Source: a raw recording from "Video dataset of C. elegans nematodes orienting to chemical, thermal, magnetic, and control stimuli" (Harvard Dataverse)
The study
The authors filmed groups of C. elegans in chemical, thermal, magnetic and control conditions to compare their migration strategies, tracking animal centroids.

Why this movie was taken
It is one of many repeat assays, one movie each, and was not chosen for what it shows. Nominally 20-30 wild-type (N2) day-1 adults, raised at 25 C, were placed in a droplet at the centre of a 10 cm agar square, at about 23 C in a 0.5 C/cm gradient (20 to 25 C edge to edge) present throughout. Its direction in the image is unknown. Worms can crawl away only once the droplet is absorbed, at an unrecorded time. Single greyscale USB-microscope view, no fluorescent marker; worms are small bright curves that merge when clumped and may leave or re-enter view. Only the central ~36 mm is seen (roughly 56 µm/pixel, inferred). 360 frames, 5 s apart, about 30 min (inferred; no clock). Undulations are not resolved. Smoothing, blurred-copy subtraction and 70% dimming of static background also dim stationary worms and leave dark halos around clumps. Fixed marks are taken to be plate features, reflections or pen marks of unknown meaning.

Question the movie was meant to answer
How, if at all, do worms released together distribute and move over time in a linear thermal gradient?

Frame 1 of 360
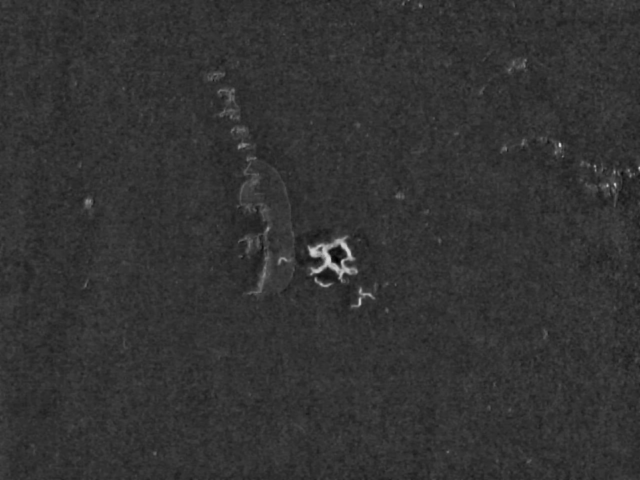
The system is a group of adult *C. elegans*, each about 1 mm long, crawling by undulations that body-wall muscle drives against the agar. From other work, the paired AFD neurons sense temperature through receptor guanylyl cyclases and cGMP-gated channels, responding to changes of hundredths of a degree. They also store a memory of recent cultivation temperature. Through interneurons such as AIY, they bias turning and run length. These worms were raised at 25 C and start near 23 C, so memory might favour the warm side, although migration toward warmth is less consistent than migration toward cold across published assays. The view spans under 2 C, and a worm crawling 1 mm along the gradient feels only about 0.05 C. The experiment asks whether such small cues give the group a shared heading or whether the worms simply disperse.

At the start, most of the group is still together: bodies overlap in a branched, looped network about 2–3 mm across, too merged to count. Residual liquid probably holds them by capillarity, though mutual contact could contribute. A few worms already lie apart, one curved beneath the clump, one on its far side and a touching pair or trio opposite, so some can probably leave. One frame cannot show movement or directional preference.

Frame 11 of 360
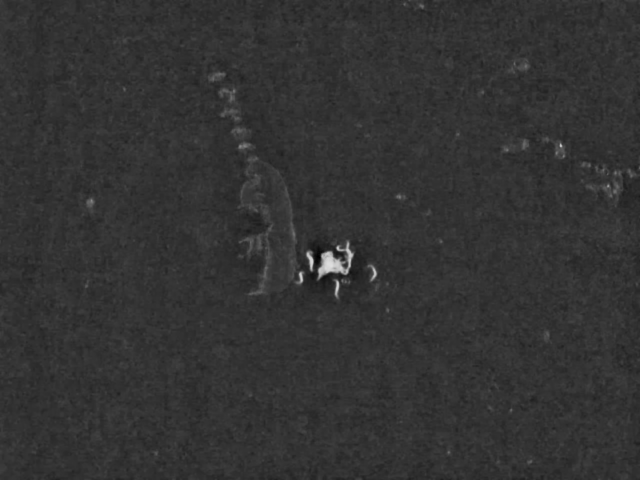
The group is doing two things at once: its core is packing together while worms at the edge break free. Over about 50 s the open network has closed into a dense mass roughly 1–2 mm across, with only a few bodies still looping out on one side. Capillary forces probably draw the bodies together as the liquid film thins, as known from worms in thin water films, though active bending could also have closed the gaps. Social attraction is less likely, because N2 carries a high-activity form of the neuropeptide receptor NPR-1 that suppresses aggregation.

One arm of the network has separated as a free worm, and another now lies clear beneath the mass, so body-wall muscle can evidently overcome whatever holds the edge. Exchange also runs inward: the curved worm first seen beneath the clump soon merged with it. Four separate worms now lie on several sides, all within a millimetre or two, giving no sign of a shared thermal heading yet.

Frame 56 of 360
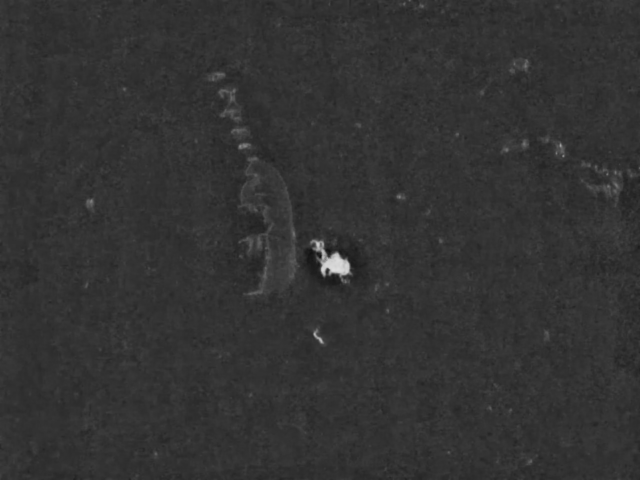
Most worms are still held in one cluster, and escape from it is mostly temporary: over nearly four minutes the number lying clear falls from four to one. Worms on the flanks merged with the mass within the first minute or so, and the later strays beside it also appear to have rejoined, so the breaking free noted earlier was not the start of steady dispersal. The mass stays about 2 mm across but keeps extending arms, opening gaps and closing them. Its members are therefore still bending, and a looped string of bodies now protrudes from one side.

Residual liquid probably still pulls in nearby worms. Local search may help: from other work, worms recently removed from food reverse and turn often, which keeps them near their starting point.

One worm, probably the same animal through the later part, has paused or turned and then crawled to about 4 mm away. That is at most 0.2 C along the gradient, and a single worm shows no group heading.

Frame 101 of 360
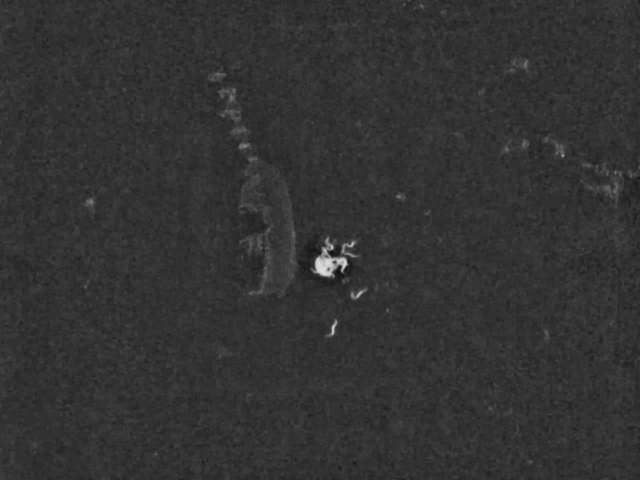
The cluster repeatedly loosens and tightens, and one worm now makes a sustained escape. Its members first spread into a looser network of separately bent bodies, then some drew back into a dense core about 2 mm across, leaving several worms beside it. A film that simply thinned would not easily explain this back-and-forth, so active bending probably works against residual adhesion.

The earlier stray probably returned, since a worm appears closer to the clump before none is distinct outside it. Later, a worm appears about 8 mm away, lingers, then runs to roughly 13 mm and is no longer seen, probably having left the view. That last run averages about 0.2 mm/s, ordinary crawling speed, and its whole path spans at most about 0.7 C.

Other free worms curl tightly near the clump, consistent with the omega turns of local search, which AWC and AIB promote after food removal in other work. Worms remain on opposite sides, so one long run shows no shared thermal heading.

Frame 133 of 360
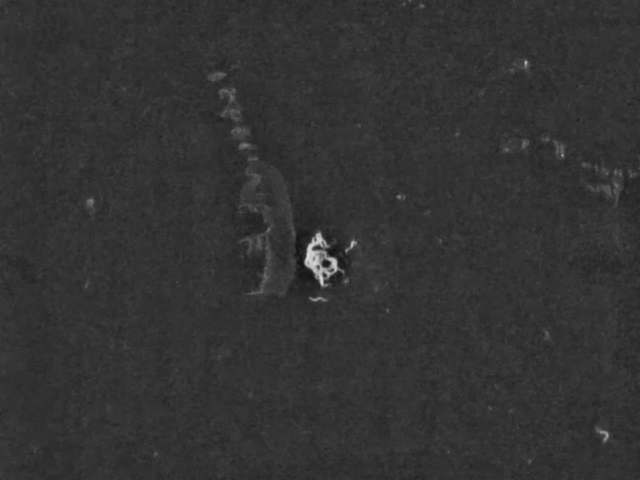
The group still behaves as a leaky, mobile cluster. Over about 160 s its dense core loosens into a looped network 2–3 mm across, with open gaps and individual bodies now resolved, while flanking worms detach and rejoin. This fits active bending against weakening but persistent adhesion. The two strays beneath the cluster probably returned within the first 25 s, so leaving remains reversible.

Nearby worms mostly reorient rather than depart. One coils tightly below the cluster and then, probably the same animal, adopts a crawling waveform about 1 mm away within 25 s, as expected after an omega turn. Another site beside the cluster stays occupied by differently bent bodies, suggesting a worm lingering or being held by residual liquid.

A distant worm is not a new escapee: it crawls into view across the edge about 15 mm from the cluster, perhaps the earlier runner turned back. It then moves at about 0.14 mm/s to nearly 19 mm out. Having turned in and then away again, it gives no sign of thermotaxis.

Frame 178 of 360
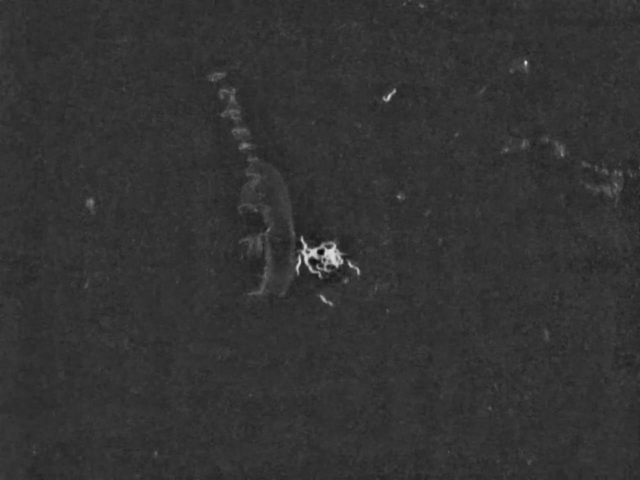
The cluster recaptures its strays, then begins to shed worms again. Within 40 s the nearby worms are no longer distinct, probably rejoined, while the distant one reaches the view's edge and is lost. For about the next minute and a half no clear free worm remains. The mass then reshapes from elongated to broad, and by the end one worm lies clear beneath it and others flank opposite sides. Active bending is probably outpulling residual adhesion again, though earlier exits were reversed.

One worm makes a clean escape. It stretches from the cluster's flank, comes free and runs from about 2 mm to 10 mm from the cluster's centre in 35 s, at about 0.25 mm/s. It then coils, doubles back by about 2 mm and coils again, ending near 10 mm. This fits a run broken by omega-like turns, which AVA command interneurons and head motor neurons drive in other work.

The run spans at most 0.5 C and heads roughly at right angles to the previous distant worm's position, so no common thermal heading is evident.

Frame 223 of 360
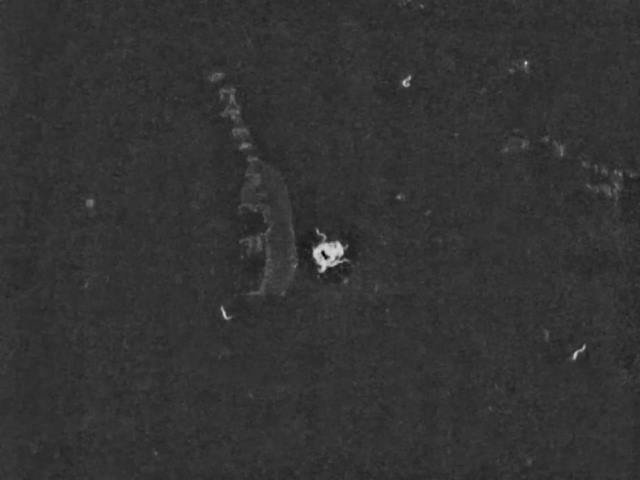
The group splits more sharply into a tight cluster and distant explorers. Over about four minutes the loose network contracts into a compact ring of bodies about 2 mm wide, and the flanking worms that coil and uncoil beside it mostly rejoin. One worm reaches about 4 mm, then works back and is recaptured, so residual adhesion and local turning still retain nearby worms.

Another probably escapes the opposite flank, crosses beyond the adjacent plate mark and ends nearly 7 mm out. The earlier runner reaches the view's edge about 15 mm from the cluster. A worm, probably the same animal, then crosses that edge in and out several times before coming back inward and hooking at about 10 mm.

A further worm enters at a corner of the view about 20 mm away, so it is not a fresh departure. It runs at roughly 0.15 mm/s, slows and turns back on itself. Strays lie on three sides and change course repeatedly, which favours individual search over a shared thermal heading, though three animals are weak evidence.

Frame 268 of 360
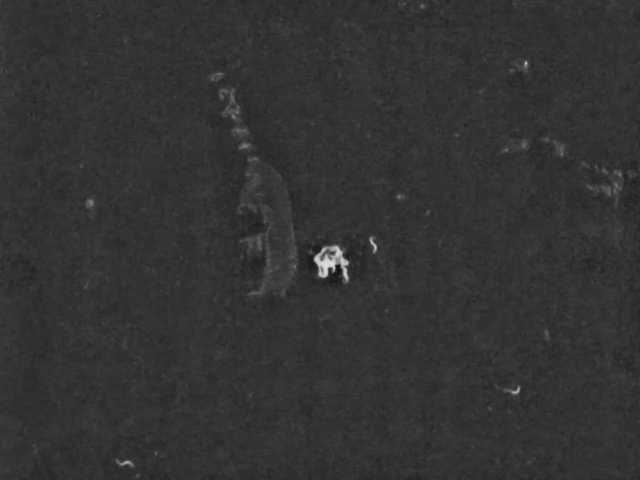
The cluster loosens again without dissolving, while the distant worms explore along separate paths. The tight ring opens into radiating bodies, then draws into an open arch about 2 mm wide. One worm lies clear beneath it and a second, hooked worm briefly joins it; only one remains distinct by the end, about 2.5 mm off another flank. The other probably rejoined, so recapture continues.

The worm beyond the plate mark reorients for about 40 s, then runs 9 mm at roughly 0.13 mm/s. It next curves back on itself and stays within about 2 mm, ending near 16 mm from the cluster. The opposite explorer coils, moves about 2 mm, doubles back and later heads partly inward. A third reaches the view's edge, turns along it and probably leaves.

This is run-and-turn search, in which other work has AIY prolonging runs and AIB and AVA promoting reversals. A thermal signal from AFD could bias such turns weakly, but these divergent headings show no shared bias.

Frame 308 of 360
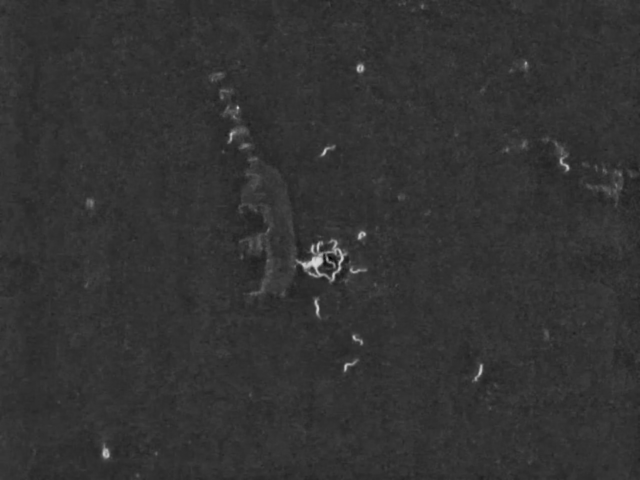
The cluster is now shedding worms faster than it recaptures them: about eleven lie clear, up from three, the widest dispersal yet. Release begins about 50 s into the interval, when two worms slip out beneath the radiating bodies. The mass later opens into a looped network nearly 3 mm wide with one compact knot. Residual liquid has probably thinned enough for bending muscle to win more often, though less neighbour contact as worms leave could also loosen the rest.

The new escapees behave differently. One runs about 17 mm at 0.2 mm/s and leaves the view. Another runs to about 16 mm, turns and comes 6–7 mm back.

Not every stray is new. One entered from the view's edge, came about 3.5 mm inward, then lingered and coiled. The explorer that had turned inward ran about 20 mm at 0.19 mm/s, passing within about 5 mm of the cluster without rejoining, and continued to the plate mark's far side. So its inward run was not a return. The worm 16 mm out stayed within about 2 mm and later coiled, so local search continues far from release.

Free worms now surround the cluster at roughly 2–16 mm. This spread favours individual dispersal over a strong thermal heading, but a weak bias could remain hidden.

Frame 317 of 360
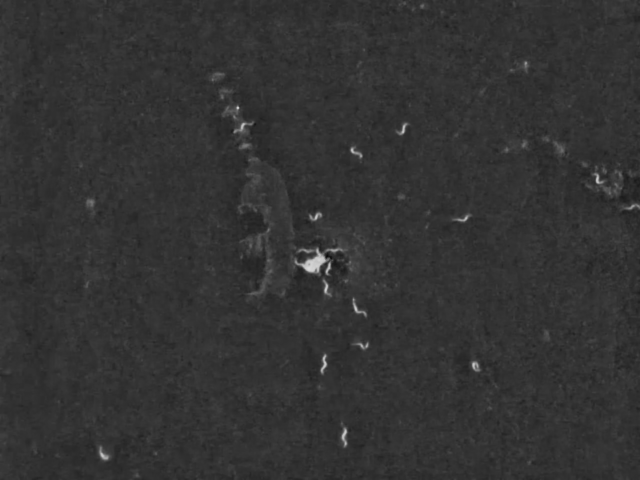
The cluster keeps losing members: about fourteen worms now lie clear, up from eleven, although at least one of these entered from the view's edge. The ring of bodies has given way to a compact knot with a few radiating worms. Two worms exit below and one above, while one of the flank worms runs at about 0.15 mm/s to some 8 mm out. Release is now outpacing recapture, as expected if residual adhesion is weakening.

Two free worms below the cluster meet, overlap for about 5–10 s and separate, and one runs to nearly 10 mm. Contact alone therefore need not hold worms together, which favours a sticky release site over social attraction.

Farther out, one coiled worm straightens and runs about 4 mm inward, while another doubles back and coils. More strays lie on the side away from the plate mark, but whether temperature, the mark or chance explains this is unclear, and their headings still diverge.

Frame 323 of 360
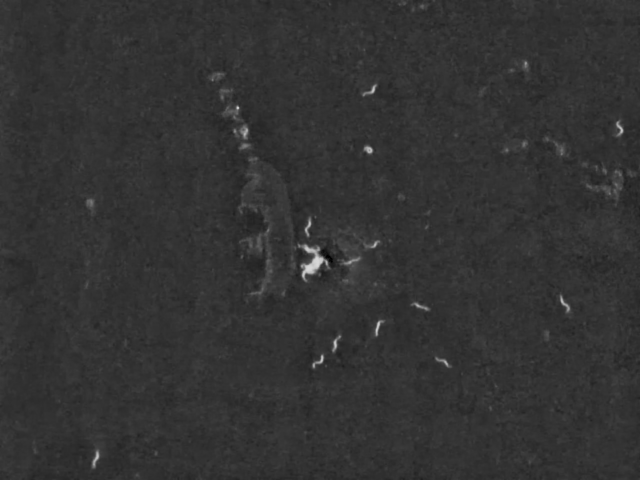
The cluster goes on losing members with no visible recapture over about 30 s. One worm at its edge slips free and curves away, ending nearly 3 mm from where it started. Another then pulls out of the same flank at about 0.08 mm/s. Their exits replace two worms lost at the view's edge, so roughly thirteen remain clear. The visible count therefore now understates dispersal. A core of bent bodies persists, so residual adhesion has probably weakened rather than vanished.

Outside, the worms differ in behavioural state. One makes a smooth, curving run of about 7.5 mm at roughly 0.25 mm/s, matching the fastest earlier run, and at most 0.4 C along the gradient. Others stay local: the worm above the cluster bends into a V, coils and straightens within about 1 mm, as in an omega turn, while the distant coiled worm straightens, recoils and then heads partly inward.

Most strays still lie away from the plate mark, but their mixed headings could reflect release geometry or chance as easily as temperature.

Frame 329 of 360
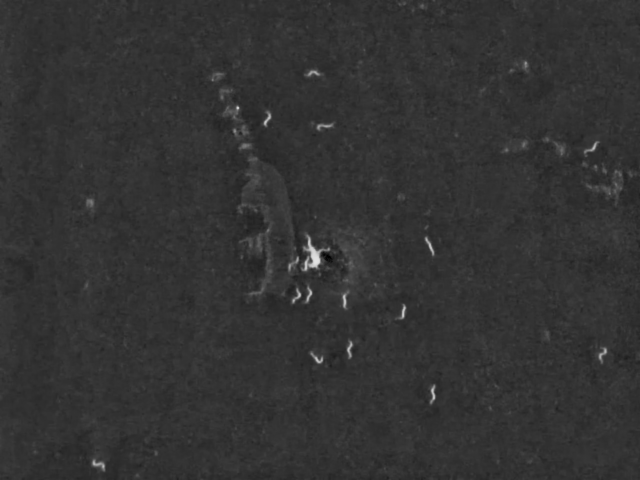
The cluster is again both recapturing and releasing worms, so the lack of recapture in the last interval did not mark its end. Within about 15 s the worm above the mass and the one that had just pulled out of its flank both merge back in. Three others then work free underneath and beside the plate mark, two ending almost parallel about 2 mm away. Residual adhesion probably still holds worms that pass close, while bending muscle frees others.

About fifteen worms now lie clear, but one simply emerged from beside the dotted mark, so it is not a fresh escapee.

One flank worm coils, straightens and heads back before passing beneath the cluster, a sequence that fits an omega turn reversing its heading. Farther out, another runs 2 mm inward, turns or reverses, then travels about 3 mm outward at roughly 0.2 mm/s. Others linger, hooked or V-shaped. Such frequent course changes, in differing directions, still favour individual local search over a shared thermal heading.

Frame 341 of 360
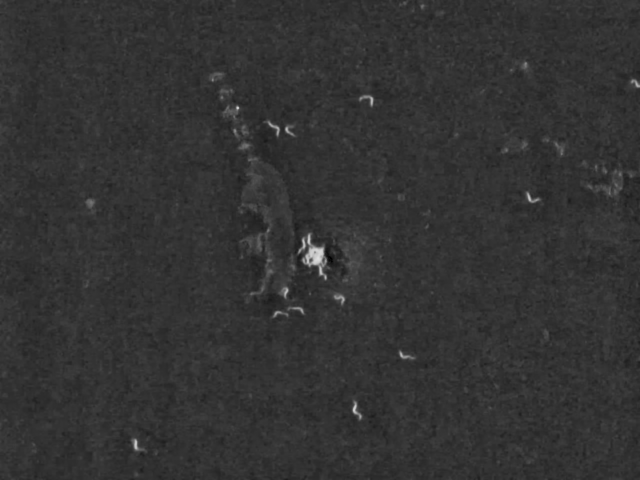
The cluster stops visibly shedding worms for this minute, while free worms carry dispersal past the view. About twelve lie clear, down from fifteen: two worms run out along the lower edge, one of them at about 0.2 mm/s, and a third leaves at the side. A worm appears farther along that same side 30 s later, plausibly the same animal turned back. The flank worm crosses onto the plate mark, then either rejoins or is hidden there. The remaining mass broadens into a looped network about 2 mm wide, with one body protruding below, so its members are still bending against adhesion.

Turns again punctuate runs. Below the cluster, one worm arches, curls into a tight ring, then runs 3 mm outward, a clear omega-like turn. Another runs nearly 6 mm away, then hooks. Above, two worms overlap and part within about 20 s, again arguing that contact alone does not hold worms.

One distant worm heads inward as others run out, so no shared thermal heading is evident.

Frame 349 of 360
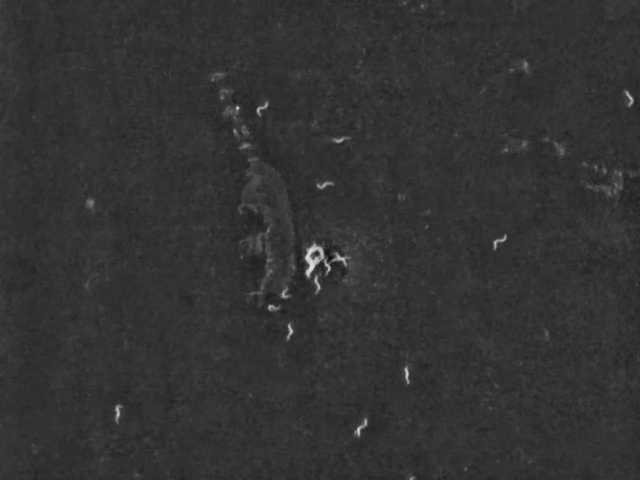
The cluster resumes shedding worms and is now thinly populated. Over 40 s its compact knot opens into a ring of bodies about 1 mm wide with a short tail. Worms slip from its lower side, and one, probably from this group, reaches about 4 mm out. Remaining adhesion evidently yields to bending more often, but traffic still runs both ways: a worm coiled below the cluster for about 15 s straightens, returns to its flank and crosses other bodies there. The clear count, about thirteen, rises by only one, partly because of this return.

Inward runs are common among the free worms. One from above covers about 5 mm at 0.13 mm/s to within 4 mm of the cluster. A distant worm coils, then runs nearly 4 mm partly inward at about 0.19 mm/s, as after an omega turn. Two pairs overlap and part. Inward runs from different sides fit random reorientation better than a shared thermal heading, though attraction back to the group cannot be excluded.

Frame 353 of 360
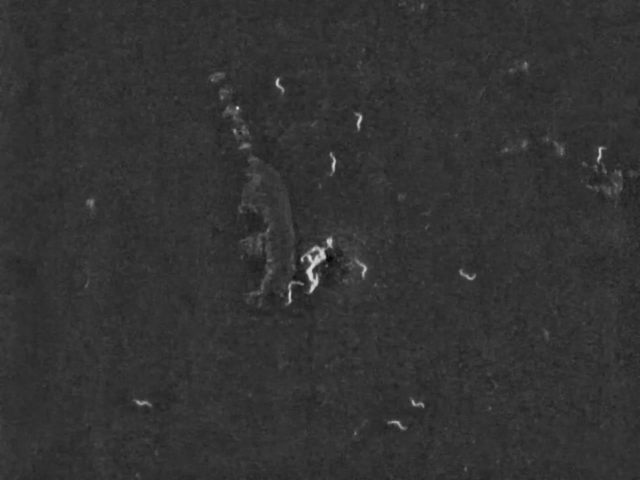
The cluster takes worms back slightly faster than it releases them, and its ring stretches into a branched chain about 3 mm long. Over 20 s the worm just beneath it merges with its tail. Two or three strays below draw in and overlap: one seems to touch the tail for a moment, while the outermost crawls about 2 mm inward at roughly 0.1 mm/s. On the opposite flank a worm pulls clear and then barely moves, so residual adhesion probably still holds the rest against active bending. About ten or eleven worms now lie clear, down from thirteen.

The worm that ran in from above curls compactly for one frame, then straightens and crawls about 1 mm back outward, as after an omega turn. So short a detour neither supports nor excludes attraction to the group as the reason for its approach. Meanwhile, one distant worm runs inward at about 0.13 mm/s, slowing as it goes, and another near the view's edge travels 3.6 mm at 0.18 mm/s. Headings remain mixed, with no shared thermal bias evident.

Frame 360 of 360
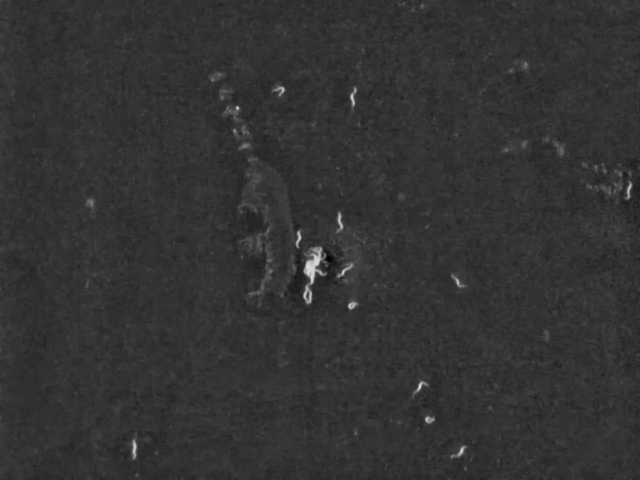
The recording ends with the cluster still intact but leaky. Over 35 s its branched chain tightens into a knot with a looped tail about 3 mm long overall, while one worm pulls out of the upper flank and doubles back within about a millimetre. Another skirts the cluster beside the plate mark, covering about 3 mm at 0.13 mm/s with at most brief contact, so any residual adhesion there is too weak to hold it. About twelve worms lie clear, up from ten or eleven, but one entered at the lower edge.

Reorientation still dominates. One worm above hooks, then runs back outward at about 0.19 mm/s, and a distant one coils and straightens outward, both omega-like. The worm that had turned outward curls again and heads about 3 mm inward, which fits either random reorientation or attraction to the group.

Dispersal after release, with individual run-and-turn search, explains these mixed headings. A weak thermal bias remains untested, because the gradient direction is unknown and many worms left late or exited view.

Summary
Wild-type adults crawl by body-wall muscle bending, while sensory circuits (AFD for temperature, in other work) adjust runs and turns. Here the release site governed when each worm's search could begin. At 0 min most worms formed a looped network 2–3 mm across, with a few nearby. Until about 22 min (frame 268) the cluster repeatedly packed and loosened, and most strays rejoined it. Residual liquid probably held them while active bending opposed it; in other work, water surface tension alone can keep touching worms together against their own muscles [PMC6379388]. A few escaped, running at roughly 0.13–0.25 mm/s, turning, and sometimes leaving or re-entering view.

Between about 23 and 25.5 min (frames 278–308) clear worms rose from about three to eleven, then reached about fifteen by 27.3 min (frame 329), partly through re-entry. Release and recapture continued until the end at about 30 min, when about twelve lay clear and a knot of bodies remained. Free worms alternated runs with coiling, omega-like turns at many distances. Inward runs were not always returns: one worm ran about 20 mm, passed within about 5 mm of the cluster and carried on past it.

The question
The movie answers this partly. It shows how the group distributes: prolonged clustering, delayed and leaky release, then individual run-and-turn dispersal. Frames 1 and 133 show retention. Frames 308, 329 and 360 show worms on several sides, with divergent headings and both outward and inward runs, so I saw no strong shared heading. Clustering itself needs no thermal gradient: in two no-stimulus recordings from the same study, a central cluster also persisted for about 15 min.

It does not show whether temperature biased movement. The gradient direction is unknown, the view spans less than 2 C, many worms left the cluster late, and exits and re-entries make the visible distribution incomplete. More strays lay away from the plate mark, but release geometry, temperature or chance could explain that.

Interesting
First, release accelerated after about 23 min. Another recording in the thermal gradient likewise kept its cluster until it opened in the last minute, so late, rapid loosening is not unique to this plate. Drying may cross a threshold, or each departure may loosen the rest. A faint textured patch shows beside the cluster only from about frame 315, after release had begun, and similar brightness shifts occurred there earlier, so it does not establish drying. I am confident of the acceleration but unsure of the cause. Varying humidity, which strengthens worm-to-worm attachment in other work [PMC6379388], droplet volume and worm number would separate these explanations.

Second, free worms met, overlapped and parted within seconds (frames 309–317 and 329–349), while worms at the release site often stayed. This suggests site-dependent adhesion rather than social attraction, with moderate confidence. Comparing dry and wet release sites, and N2 with aggregating *npr-1* mutants, would test it.

Third, worms still coiled and turned back late and far from release, as at 16 mm in frame 308. In other work, frequent turning lasts about 15 min after removal from food [PMC4358340]. Local search may persist longer here, or restart when a worm escapes, or these may be ordinary baseline turns; confidence is low because identities break. Individual tracking aligned to each worm's escape, on gradient and uniform plates, would measure turn rates and thermal bias.

